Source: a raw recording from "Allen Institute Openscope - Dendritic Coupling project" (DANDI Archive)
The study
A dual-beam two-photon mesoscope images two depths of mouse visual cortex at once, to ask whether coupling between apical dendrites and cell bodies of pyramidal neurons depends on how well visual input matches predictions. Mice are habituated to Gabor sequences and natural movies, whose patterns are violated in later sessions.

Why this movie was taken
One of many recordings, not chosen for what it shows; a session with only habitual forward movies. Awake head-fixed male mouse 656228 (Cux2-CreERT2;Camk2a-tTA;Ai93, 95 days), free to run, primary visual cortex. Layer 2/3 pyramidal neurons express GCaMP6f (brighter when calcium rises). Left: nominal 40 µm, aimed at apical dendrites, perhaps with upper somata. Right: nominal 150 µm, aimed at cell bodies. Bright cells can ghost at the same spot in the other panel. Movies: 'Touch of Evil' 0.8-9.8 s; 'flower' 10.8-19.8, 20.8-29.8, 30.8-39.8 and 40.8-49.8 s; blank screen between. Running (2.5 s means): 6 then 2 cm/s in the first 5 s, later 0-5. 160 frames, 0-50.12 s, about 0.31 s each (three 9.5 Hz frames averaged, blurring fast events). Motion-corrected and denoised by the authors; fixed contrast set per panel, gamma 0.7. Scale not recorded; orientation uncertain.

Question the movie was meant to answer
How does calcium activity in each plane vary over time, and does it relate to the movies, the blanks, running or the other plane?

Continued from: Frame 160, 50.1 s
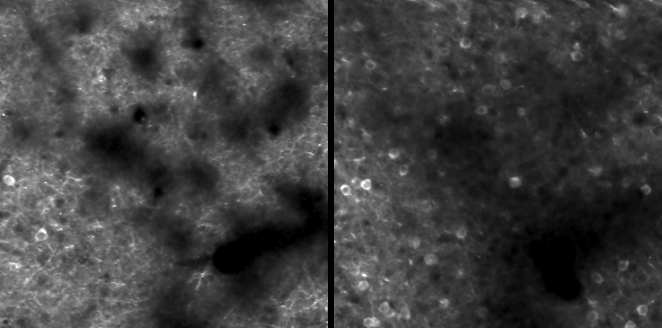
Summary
Layer 2/3 pyramidal neurons spike at their cell bodies, and their apical dendrites carry calcium from back-propagating spikes, synaptic input or local regenerative events. GCaMP6f shows this population working sparsely: most cells stay steady while a few fire briefly in turn. Deep neurons burst as the first film starts (0.9 s), and one of them fires again after three of four flower onsets (11.3, 22.1, 41.9 s). One shallow dendritic tree fires as a unit at about 6.3, 9.8, 18.6 and 27.1 s, its thin branches clearing first in some events and last in another (19.5 s), and then shows no further event. One deep soma fires about 4 and 5.5 s into both the first and third flower showings (14.8 and 16.4 s, 34.7 and 36.3 s). A deep soma beside a small vessel and the shallow branches above it are active together three times (10.1, 19.2, 41.3 s). A shallow soma fires repeatedly from 39.1 s and is at rest by 48.2 s.

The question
The movie answers this partly. It clearly shows that calcium varies over time: sparse, staggered somatic bursts at depth (0.9, 16.4-17.3, 37.2, 41.6-43.2 s), and in the shallow plane a mostly steady mesh with intermittent branch events (27.1 s). Neither films nor blanks produce a consistent population response, but single cells do repeat. One deep cell follows most film onsets, though it also fires mid-film. Another fires at matching moments of showings one and three, but not two and four. Sparse episodes fixed in film time but variable in strength are known in mouse V1, there across weeks (PMC8397750). Deep activity tends to be higher in the 2.5 s periods with more running (correlation about 0.65). The few running bouts coincide with the first film's onset and the busy moment at 37.2 s, so cause cannot be assigned. Cross-plane coupling is best supported by the vessel-side soma and its overhead branches (correlation 0.87), though no path is visible. The link at 16.4 s weakens, because the same soma's larger burst at 36.3 s barely involves the shallow process. The tree has no convincing parent soma.

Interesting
First, the dendritic tree fires as a unit four times by 27.1 s, then is not seen firing through two further flower showings. This could reflect a change in brain state, adaptation or slight loss of focus. I am confident of the events but unsure of the silence's cause. It is unlikely to be permanent: the tree fires in another recording of this field. Longer recordings with volumetric imaging, pupil tracking and running would test it.

Second, one deep soma fires twice at the same film moments in two showings and a neighbour follows it both times (16.4-17.3, 36.3-37.2 s). In another recording of this field the same soma fires about 4 and 5 s into one of two flower showings. An unreliable visual response is my reading, with moderate confidence. Many repeats, shuffled film order and running as a covariate would test it.

Third, somatic bursts do not always reach the shallow plane. The vessel-side soma's larger bursts come with bright shallow branches, its weak ones (2.8 s) do not, and the 36.3 s burst of another soma barely does. In layer 5 neurons, almost all tuft events appear at the soma while about 40% of somatic events fade before the tuft (PMC6974354); the same asymmetry may hold here. My confidence is low without traced dendrites. A structural z-stack with demixed traces and targeted electrical recording would test it.

